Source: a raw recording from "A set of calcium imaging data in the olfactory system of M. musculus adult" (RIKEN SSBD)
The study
In vivo two-photon GCaMP imaging of the adult mouse olfactory system, from sensory neurons to mitral/tufted cells, comparing activity during nasal airflow (natural breathing, artificial sniffing or continuous flow) and during odors at several dilutions.

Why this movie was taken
It is one of many trials, not chosen for what it shows, and may be uneventful. A living, tracheotomized mouse expresses GCaMP3 (brighter when calcium rises) in mitral/tufted cells; that these are dendrites in glomeruli is inferred. Odor: octylamine 1:100 (inferred from the file label) for 12 s; onset about 55 s is inferred, not recorded, so the end would be near 67 s. Artificial sniffing, one cycle per 0.6 s (inferred). Both panels show the same 481 x 24 µm strip, 0.66 µm per pixel. Top: gray fluorescence. Bottom: dF/F against the mean of 48-53 s; black no change, red +30%, yellow +80%, white +150% or more, blue -25%, cyan -50%; 4 µm blur, detector offset not subtracted. 256 frames, 0.109 s apart, each the mean of 3 scans, cover 48.0-75.9 s of an 81 s recording. No motion or bleaching correction, so tissue shifts can mimic signal changes.

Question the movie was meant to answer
Does fluorescence in this strip change around the odor exposure or with the sniff cycle, and if so where, when and in which direction?

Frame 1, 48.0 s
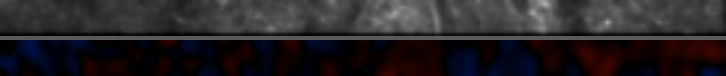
The strip probably crosses several glomeruli of the olfactory bulb, where mitral and tufted cells spread their apical dendritic tufts. From other work, each glomerulus collects axons of sensory neurons carrying one receptor type. Their glutamate depolarizes the tufts, calcium enters and GCaMP3 brightens, while periglomerular and short-axon cells restrain both the axon terminals and the tufts. Inhaled air can drive this circuit even without odor, because some sensory neurons respond to air pressure itself [PMC8007577]. In this tracheotomized mouse, the artificial sniff sets that rhythm separately from breathing. Octylamine, an amine, should excite only glomeruli whose receptors bind it, and lateral inhibition could lower calcium in others.

The tufts are now at rest, about 7 s before the inferred odor onset. Resting GCaMP3 fluorescence shows mottled, fine-textured patches, probably dendritic neuropil, separated by darker gaps that may be glomerular borders or vessels. Against the 48–53 s mean, calcium signal is slightly high in the broadest bright patch and in the one holding a bright spot, and slightly low between them. These weak, mixed deviations, nearly all below 10%, could be ongoing or sniff-linked activity, noise or tissue movement; one frame cannot separate them. No glomerulus stands out as strongly active.

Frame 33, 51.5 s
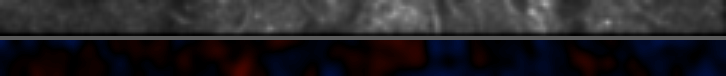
The tufts stay at rest, with no glomerulus making a sustained calcium rise or fall, as expected about 3.5 s before the inferred odor onset. The broadest bright patch starts slightly above its baseline mean, falls slightly below it near 50 s and is slightly above again at 51.5 s. Other regions also change sign, but averaged over a whole patch they stay within about 6% of baseline, so the raised calcium noted earlier in two patches was not a lasting state.

Some of this is probably movement. The bright spot dims near 50 s and returns by 51 s while a thin process beside it sharpens and fades, as if tissue slipped slightly through the focal plane. Breathing or heartbeat could do this, although a brief calcium change in one dendrite or cell remains possible.

Any calcium change locked to the sniff must be only a few percent here, so moving air alone is exciting these tufts very little. An odor response would have to be larger, or outlast this flicker within one glomerulus.

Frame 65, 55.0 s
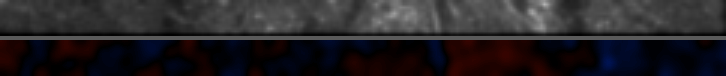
The mitral and tufted cell tufts are still near rest at the inferred odor onset, with no glomerulus showing a clear, sustained calcium change. The sniff already leaves a faint trace: from 48 to 55 s, dendrites between the broadest bright patch and the neighbouring beaded patch waver by about 1% above and below their mean with a 0.6 s period, and the same faint rhythm recurs in three other trials. It may be airflow-driven sensory input or a tiny tissue movement; either way, air without odor drives these tufts very little.

Those dendrites are also faintly above baseline at 54.5 and 55.0 s. They were slightly raised at 52.0 s and low at 52.7 s, so this is not yet a response. The patch beyond, which held the bright spot, dips by about 5% at 54.5 s and has partly recovered by 55.0 s. Lateral inhibition could lower calcium this way, but so brief and weak a dip does not show it.

A thin curved process nearer the opposite end brightens and sharpens at 53.8 s, then fades by 55.0 s, which fits tissue slipping through focus better than glomerular activation. Even if the valve opened at 55 s, odor delivery, the next inhalation, receptor transduction and GCaMP3's slow rise would probably delay any visible response.

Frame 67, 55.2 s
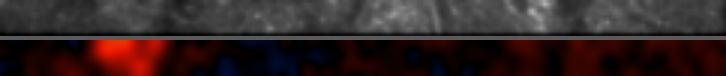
The tufts of one glomerulus, probably, are now taking up calcium together. A dim patch about 50 µm wide, beside the dark gap with the thin curved process, goes from near baseline at 55.0 s to about 10% at 55.1 s and about 20–35% above baseline at 55.2 s. Its fluorescence also brightens in the raw image while neighbouring structures hold their position, so calcium entry explains this better than slipping focus. The sharp limits and near-simultaneous rise fit shared sensory input, probably glutamate from axons of one receptor type, exciting several mitral or tufted cells.

Octylamine is the likely trigger, because the same glomerulus switches on at 55.4–55.6 s in three other octylamine trials, which a spontaneous burst would not do. I expected a longer delay; the inferred onset may be slightly early or late, or the odor arrived just as air was drawn in. The other patches stay within their earlier flicker, and the one that dipped is back slightly above baseline, which argues against lasting inhibition there.

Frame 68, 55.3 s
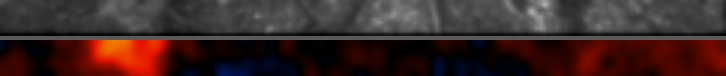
The mitral and tufted tufts in the responding glomerulus keep gaining calcium. Their signal averages about 35% and climbs to about 50% above baseline at its strongest, on the side away from the dark gap. Some dendrites there may receive stronger input or contribute more of the GCaMP3 signal. The rise has now continued over three successive frames and exceeds all the earlier flicker, which supports a real, shared activation. Glutamate is probably still driving the tufts, although GCaMP3's slow rise could also be lagging behind calcium that entered moments ago.

The tissue just outside the active patch is only faintly raised, and blur or out-of-focus light could explain that. Tufts at the far end of the strip have gained about 10% together, roughly twice their largest earlier wobble, so they are probably starting a weak response of their own. Tufts between the two areas average no change, so nothing shows lateral inhibition. The climb has lasted less than one 0.6 s sniff cycle, but seven seconds of plain airflow raised no tuft like this, so odor is the likelier driver.

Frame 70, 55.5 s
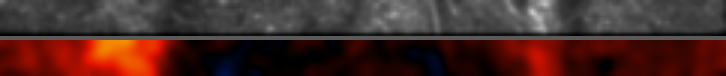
The response is recruiting more tufts while the first glomerulus levels off. Its mitral and tufted dendrites now average about 40% above baseline, with the strongest part near 55%, so calcium entry may be coming into balance with clearance, or GCaMP3 is nearing its peak for this burst of input.

Tufts on the side away from the dark gap, near baseline at 55.3 s, rise step by step to roughly 15–25% by 55.5 s. Because this extends some 60 µm to the end of the strip, blur alone no longer explains it. A neighbouring glomerulus probably receives weaker or later input, though out-of-focus fluorescence from deeper active dendrites could contribute.

The brightest beaded patch also climbs to about 20–25% over these frames. This may be a third responding glomerulus, but its high-contrast beads change slightly in appearance, so tissue movement could contribute. The far-end patches hold near 10% without growing, and the middle tufts remain near baseline, so the activation is selective. One sniff cycle has still not passed.

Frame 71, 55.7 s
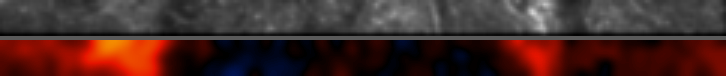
The first glomerulus has stopped gaining calcium while the beaded patch is still filling. The tufts of the first stay near 40% above baseline on average, with the strongest part about 55%, so extrusion and buffering probably now match or slightly exceed calcium entry. About 0.6 s has passed since its rise began, without a second step up, so repeated sniff-driven input is not yet visible.

The beaded patch climbs to about 25–30%, and the rise widens toward the middle of the strip. Its bright bead stays nearly in place, which makes a real, later or slower calcium response more likely, though slight movement could still contribute. The tufts flanking the first glomerulus hold near 15–20%.

Tufts beyond the dark gap dip faintly below baseline in patches, but their average is unchanged. Periglomerular or short-axon inhibition could lower single patches, but this is no larger than earlier flicker and must persist to count.

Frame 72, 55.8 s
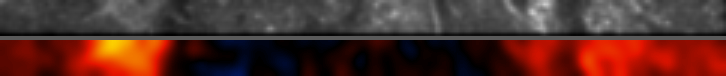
A new set of tufts is now taking up calcium, and the first glomerulus is being driven again. Across the dark gap beyond the beaded patch, the far-end tufts jump from roughly 6–10% to about 20–35% above baseline in one 0.11 s frame, over some 90 µm. The patch nearest the gap rises most and also brightens in the raw image. Because the rise is broad and the neighbouring bright bead barely moves, a burst of sensory input to one or two more glomeruli is likelier than movement, though a shift in focus could add to it.

The first glomerulus climbs again, to about 50% on average and 70% at its strongest part. This second step follows the first by about one 0.6 s sniff cycle, so the next inhalation may have delivered more odor, but two steps do not prove sniff locking.

The beaded patch holds near 25% without a matching jump, and the tufts flanking the first glomerulus ease slightly. The middle tufts stay near baseline, and their faint dip is patchy and no deeper, so inhibition remains unshown.

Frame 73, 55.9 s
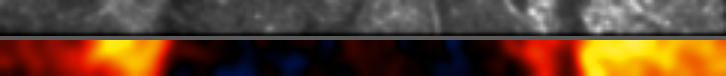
The far-end tufts are now filling with calcium fastest and have overtaken the first glomerulus. In one 0.11 s frame, the patch nearest the dark gap rises from about 30–40% to 75–85% above baseline, and the tufts beyond it from roughly 20–30% to 50–70%. The raw image brightens too, with its dendrites largely in place, while the middle tufts stay near baseline. Strong shared input from sensory axons therefore explains this better than movement. The uneven strength may mean two glomeruli, or one unevenly driven.

These tufts rose only weakly after the first glomerulus's initial step, so odor probably reached their receptors at a higher concentration on the next inhalation. Slower transduction or a build-up of glutamate release could also explain the delay.

The first glomerulus reaches about 65–75%, and its side next to the gap has caught up, so the second step now involves most of its tuft. Flanking tufts also recover slightly, but the beaded patch gains little. The middle shows no deepening inhibition.

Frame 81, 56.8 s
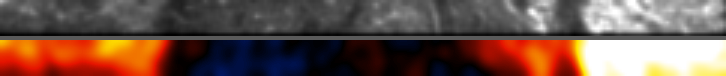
The far-end tufts are accumulating calcium in steps, as expected if each inhalation adds input before the last calcium or GCaMP3 signal has cleared. They reach about 90–120% above baseline by 56.0 s, level off until 56.3 s, then climb again to 150% or more by 56.6 s. The display then largely saturates, hiding much of any further gain, although a small dip shows at 57.0 s just after the interval's last step. The second climb follows the 55.8 s jump by about one 0.6 s sniff cycle, which strengthens but does not prove sniff locking.

The first glomerulus peaks near 56.0 s at about 70% and eases to about 50–60% with only a small third bump, perhaps through adaptation or presynaptic inhibition. Its outer flanking tufts instead rise at 56.2 s, slip back, then reach about 40%. This opposite course makes a separate glomerulus likelier than blur. The beaded patch gains slowly to about 45%.

Middle tufts beyond the first dark gap now sit about 3–4% low across some 90 µm, starting near 56.1 s. A dip of similar size begins in the same tufts in three other trials of this odor, so chance drift is unlikely. Lateral inhibition has become plausible, but reduced sensory glutamate, which usually accompanies such falls in other work [PMC8059884], or light absorption by inflowing blood could also cause it.

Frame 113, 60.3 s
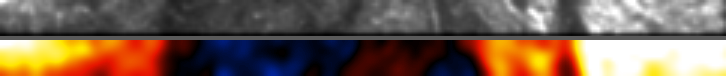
The system is settling into a sustained response that the sniff now visibly paces, while slower glomeruli catch up. Far-end tufts dip out of saturation once per 0.6 s cycle, by at least 10–20% each time, and the beaded patch swings between about 40 and 60% at the same period. Residual sideways motion at that rhythm is below 0.1 µm, and the middle tufts barely share it, so each inhalation is probably delivering a fresh burst of sensory input.

Tufts on the middle side of the beaded patch climb from about 20% at 56.8 s to about 70% between 58.5 and 59.2 s, brightening in the raw image too, then ease to about 55–60%. A weakly sensitive receptor or accumulating odor could explain the delay. The outermost tufts beyond the first glomerulus also climb, from about 35% to 80% on average and 150% at their edge by 58.5 s, then hold. The first glomerulus rises and falls irregularly between about 30 and 65%, strengthening the case for separate glomeruli.

The middle tufts' dip deepens slowly to about 5% and has lasted 4 s beside a slightly raised patch. Uniform bleaching cannot explain that pattern; lateral inhibition or reduced sensory input gains support, but blood absorption could contribute.

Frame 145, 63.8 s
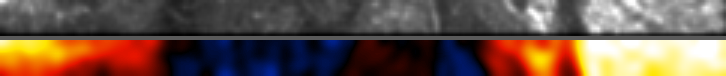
The tufts that responded last are now losing calcium, although the odor should still be present until about 67 s. On the middle side of the beaded patch, they slide from about 55% to 20% above baseline in small 0.6 s waves. They also dim in the raw image, while the adjacent bright bead keeps its place and averages about 60%. Uniform bleaching or a large shift cannot explain that contrast, so excitation has probably weakened there. Sensory neuron adaptation is a good candidate, because habituation to long odor exposure has been traced mainly to the periphery in other mice [PMC4585128]; presynaptic inhibition of axon terminals could add to it.

The far-end tufts keep their strong input but slip out of saturation between breaths, swinging from about 140% to 115–120% once per 0.6 s sniff. Their calcium therefore tracks single inhalations instead of staying at a plateau. The first glomerulus falls irregularly to about 15% by 62.9 s and is back near 25% at 63.8 s; its outermost neighbours decline from about 85% to 60%.

The middle dip stays near 5%, while the patch beside it stays slightly raised and the dendrites on that patch's other side sink about 5% below baseline. Weaker input or lateral inhibition remains possible; a slow sideways drift of about half a micrometre could contribute at sharp edges.

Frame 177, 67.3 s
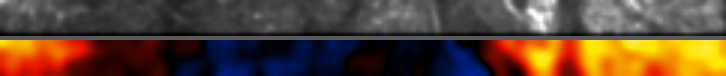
The far-end tufts are now losing calcium quickly, as expected if octylamine is clearing from the nose. Until 67.0 s each sniff still refills them: their signal swings between peaks and troughs about 20–25% apart every 0.6 s, on a slowly falling mean, and last peaks near 115% at 66.9 s. It then drops straight to about 70–75% by 67.3 s, below every earlier trough, so this is more than one low phase of the cycle. The raw image dims too, while the dendrites keep their pattern. The drop comes close to the inferred odor end, so weaker sensory input, with calcium extrusion taking over, is likely.

The first glomerulus began fading sooner: it drops to about 10–15% by 64.3 s, recovers slightly at 65.5 s and is near 7% by 67.3 s. Its early decline fits adaptation or presynaptic inhibition better than odor removal. Its outermost neighbours fall more gradually, to about 40–50%. They swing with the same period, but their peaks trail the far-end peaks by about 0.14 s, so each glomerulus has its own place in the sniff cycle.

The beaded patch's bright bead does not fade; it climbs to nearly 80% at 66.3–66.5 s before easing to about 65%. The middle dip also persists near 5%; if responding glomeruli cause it by lateral inhibition, it should shrink as they quieten.

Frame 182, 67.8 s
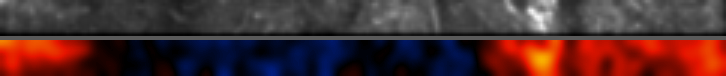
The far-end tufts are emptying of calcium, which probably means their octylamine-driven input has largely stopped. They fall in every frame, from about 70–75% to 20–30% above baseline, with the loss slowing toward the end. Their decline has now run for about 0.9 s since the last peak, one and a half sniff cycles, without a rebound, so a single low sniff phase no longer explains it. The part nearest the dark gap halves in roughly 0.3 s, close to the few tenths of a second GCaMP3 itself can need to dim (0.22 s in heart cells [PMC4630588]), so the true calcium fall may be faster.

The outermost tufts beyond the first glomerulus ease more slowly, to about 25–30%, and their next sniff-linked peak barely appears. The beaded patch's bright bead loses about a quarter of its signal, to about 50%. Lingering input or slower clearance could hold them up. The first glomerulus is back near baseline.

The middle dip has not shrunk as the responders quieten. This weakens moment-to-moment lateral inhibition as its cause, although inhibition, reduced sensory input or a blood-flow change could outlast the odor.

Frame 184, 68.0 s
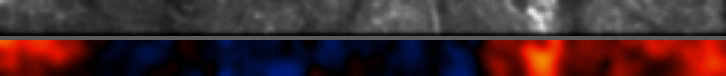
The far-end tufts have almost finished clearing their odor-driven calcium, but not evenly. Those nearest the dark gap, which had the strongest early rise at 55.8–55.9 s, fall from about 22% to 13% above baseline. Most of this loss comes by 67.9 s, then it slows, as expected when extrusion and GCaMP3 unbinding approach rest without new input. Tufts toward the outer edge stay near 25–35%. This split favours two glomeruli, or one unevenly driven, over a shared drop caused by movement, because the dendrites keep their places in the raw image.

The bright bead slips slightly, to about 40% on average and 55% at its brightest, and the outermost tufts beyond the first glomerulus also lose a little as the low phase of their sniff cycle arrives. The first glomerulus now flickers at or slightly below baseline.

The middle dip shifts in pattern and stays near 4–5%, so it is clearing far more slowly than the far-end calcium. The interval is too short to show sniff locking.

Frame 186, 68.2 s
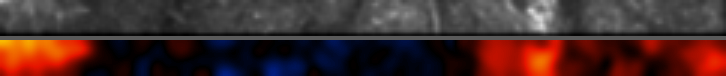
The outermost tufts beyond the first glomerulus are taking up calcium again, although the odor should be gone. They climb over two frames, from about 20% to 37% above baseline on average and to about 60% at their strongest, and brighten in the raw image. The timing fits the next beat of their 0.6 s sniff rhythm, after one weak beat at 67.6–67.7 s as the odor ended. The tufts on the middle side of the beaded patch rise with them, from 13% to 22%, so the same inhalation probably excites both. A similar trough and rebound follow the odor in three other trials, so a chance burst or focus shift is unlikely. Residual octylamine, an off response, or heightened sensitivity to airflow could supply the drive.

The far-end tufts do not rebound and the bright bead slips to about 37%, so the renewed drive is selective. That separates these outermost tufts further from the first glomerulus, which stays near baseline.

The dip toward the beaded patch reverses within 0.2 s, from about 5% low to 2% high, in step with the rising tufts, so this part reflects sniff-linked calcium beside them. The rest of the middle eases only slightly.

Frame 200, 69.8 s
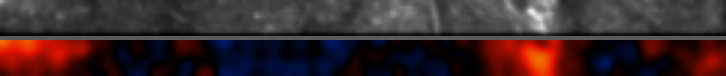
The outermost tufts beyond the first glomerulus are still being re-excited after the inferred odor end, and their calcium follows the sniff. They peak at about 45% near their outer edge at 68.2, 68.9 and 69.4 s and fall to about 25–33% at 68.6, 69.2 and 69.8 s, one 0.6 s cycle apart. The tufts on the middle side of the beaded patch swing with them, between about 10–15 and 20–27%. Residual tissue motion at that rhythm is below 0.1 µm and the middle tufts barely share it, so repeated sensory input is far likelier than focus shifts. Before the odor, the sniff moved the outermost tufts by less than 1%, so airflow alone seems insufficient; residual octylamine, or lasting sensitization to airflow, is likelier.

The far-end tufts keep emptying: their outer half slides from about 18% to 8%, and those nearer the dark gap reach baseline. The bright bead stays near 35–45%, strengthening slightly at 69.2 s while the outermost tufts weaken, so a shared brightness change cannot explain both.

The middle dip stays near 3–4%, shallower than during the odor. A slow recovery cannot be bleaching; inhibition, reduced sensory input or blood absorption lifting gradually remains possible.

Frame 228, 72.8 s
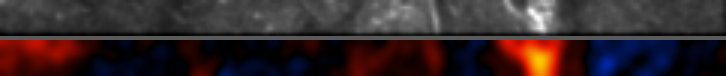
The outermost tufts beyond the first glomerulus are slowly losing their prolonged drive, one sniff at a time. Their calcium still rises every 0.6 s, near 70.1, 70.8, 71.3, 71.9 and 72.5 s, but at the outer edge the peaks sink from about 37% to 26% and the troughs from about 23% to 15%. The tufts on the middle side of the beaded patch keep the same rhythm more weakly. Residual octylamine may be running out, with each inhalation still carrying a little to sensitive receptors.

The far-end tufts finish emptying at their outer edge, while those nearest the dark gap sink to about 5–8% below baseline. The same undershoot appears in the other trials, so after-inhibition of the most strongly driven tufts is possible, though drift or a blood-flow change could contribute.

The bright bead climbs again, from about 37% to 51%, while the signal around it narrows. Slow clearance, proposed earlier, cannot explain a new rise. It recurs in the other trials at about this time, so renewed activity in one dendrite or cell is likelier than a chance shift, though repeatable movement of this high-contrast structure is not excluded.

The middle dip shrinks from about 3% to nothing, and the broadest bright patch turns faintly positive. Bleaching alone cannot do that, and a sideways drift that began around the odor has not reversed, so slowly lifting inhibition or returning blood and sensory input fits better.

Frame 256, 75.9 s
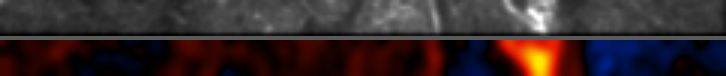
The outermost tufts beyond the first glomerulus are finally coming to rest, about 9 s after the inferred odor end. Sniff-linked peaks still mark their decline, at about 25% near 73.2 s, 20% at 73.7 s, 19% at 74.4 s and 14% at 75.5 s, before they reach about 4%. So their late drive, perhaps residual octylamine, fades with successive breaths.

The bright bead and its slanting process instead hold near 50–58% on average and 70–80% at their brightest. Ongoing activity in one cell or dendrite, or a lasting shift into focus, could keep them raised while the neuropil empties.

The far-end tufts nearest the dark gap stay about 5–8% low, and the deficit spreads outward by 75.9 s; after-inhibition, drift or a blood-flow change remains possible. The middle tufts are back at baseline from about 73 s and turn faintly positive in the last frame, so bleaching does not explain their earlier dip.

Overall, several tufts gained calcium selectively around the odor and mostly lost it afterward, and several followed the sniff's 0.6 s rhythm during the odor or after it. The middle tufts fell slightly, but whether odor-driven inhibition caused this remains unproven.

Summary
In the olfactory bulb, sensory axons sharing a receptor converge on one glomerulus and excite mitral/tufted dendrites, whose calcium entry brightens GCaMP3. These tufts only flickered from 48.0 to 55.0 s, with a sniff rhythm of about 1%. One glomerulus then gained calcium at 55.1–55.2 s, averaged about 70% above baseline near 56.0 s and faded early and irregularly, with under 10% left by 67.3 s. Far-end tufts gained about 10% at 55.3 s, jumped at 55.8–55.9 s, climbed in steps to 150% or more by 56.6 s and then rose and fell with every sniff, still peaking near 115% at 66.9 s. They lost most of that calcium in about a second, probably because sensory input stopped. Slower tufts beside the beaded patch peaked near 58.5–59.2 s and declined during the odor. The outermost tufts also built up by 58.5 s, dipped as the odor ended, then kept pulsing with the sniff while fading to near rest at 75.9 s. Different receptor sensitivity, peripheral adaptation [PMC4585128] and presynaptic inhibition could produce these separate courses. Middle tufts fell about 5% during the odor and returned to baseline by about 73 s.

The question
Yes, for both. Fluorescence changes around the odor: several areas rise, beginning within about 0.2 s of the inferred onset, and the far-end tufts fall steeply near its inferred end (67.0–68.0 s). Three other octylamine trials show the same areas rising and falling in the same order, so the response is stimulus-locked, not chance or drift. Without a recorded valve time or a blank trial, octylamine itself is very likely but not proven as the cause. It also follows the sniff cycle. During the odor, far-end tufts swing by about 20% peak to trough every 0.60 s, and the outermost tufts, slow tufts and bead by about 7–12%; after it, the outermost and slow tufts continue by about 9–11%. Outermost peaks trail far-end peaks by about 0.14 s in all four trials. The far-end jump comes at different times, 55.8–56.2 s, but at nearly the same phase of that rhythm, as expected if an inhalation carries the odor in. Motion at this rhythm is below 0.1 µm, so calcium explains it better, although no sniff signal was recorded. Decreases are small: the middle dip (about 5%) recurs in the same tufts in all four trials and recovers slowly, which excludes bleaching alone and makes chance drift unlikely. Inhibition, reduced sensory glutamate or blood absorption could cause it.

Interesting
1. Neighbouring tufts followed different time courses and peaked at different phases of the sniff: early and fading, stepwise and sustained, or slow with a decline during the odor. Receptor affinity, adaptation or presynaptic inhibition could separate them. I am confident of the differences, since they repeat, but not of their cause. Repeated dilutions, with axon-terminal and dendritic calcium imaged together, would test this.

2. The outermost tufts kept pulsing with the sniff for about 8 s after the odor, while the far-end tufts emptied. The same rhythm was about ten times weaker before the odor, so airflow alone seems insufficient; residual octylamine on a sensitive receptor, or lasting sensitization, could explain this. My confidence is high that it is neural and low about its cause. Measuring odor at the nose, changing its duration and adding blank trials would help.

3. The bright bead fell after the odor, then climbed again from about 70 s and stayed raised through 75.9 s, and it did so in all four trials. One cell or dendrite may resume activity after the odor, but a repeatable focus shift is possible, so confidence is moderate. Volume imaging with a calcium-insensitive red marker would separate these.

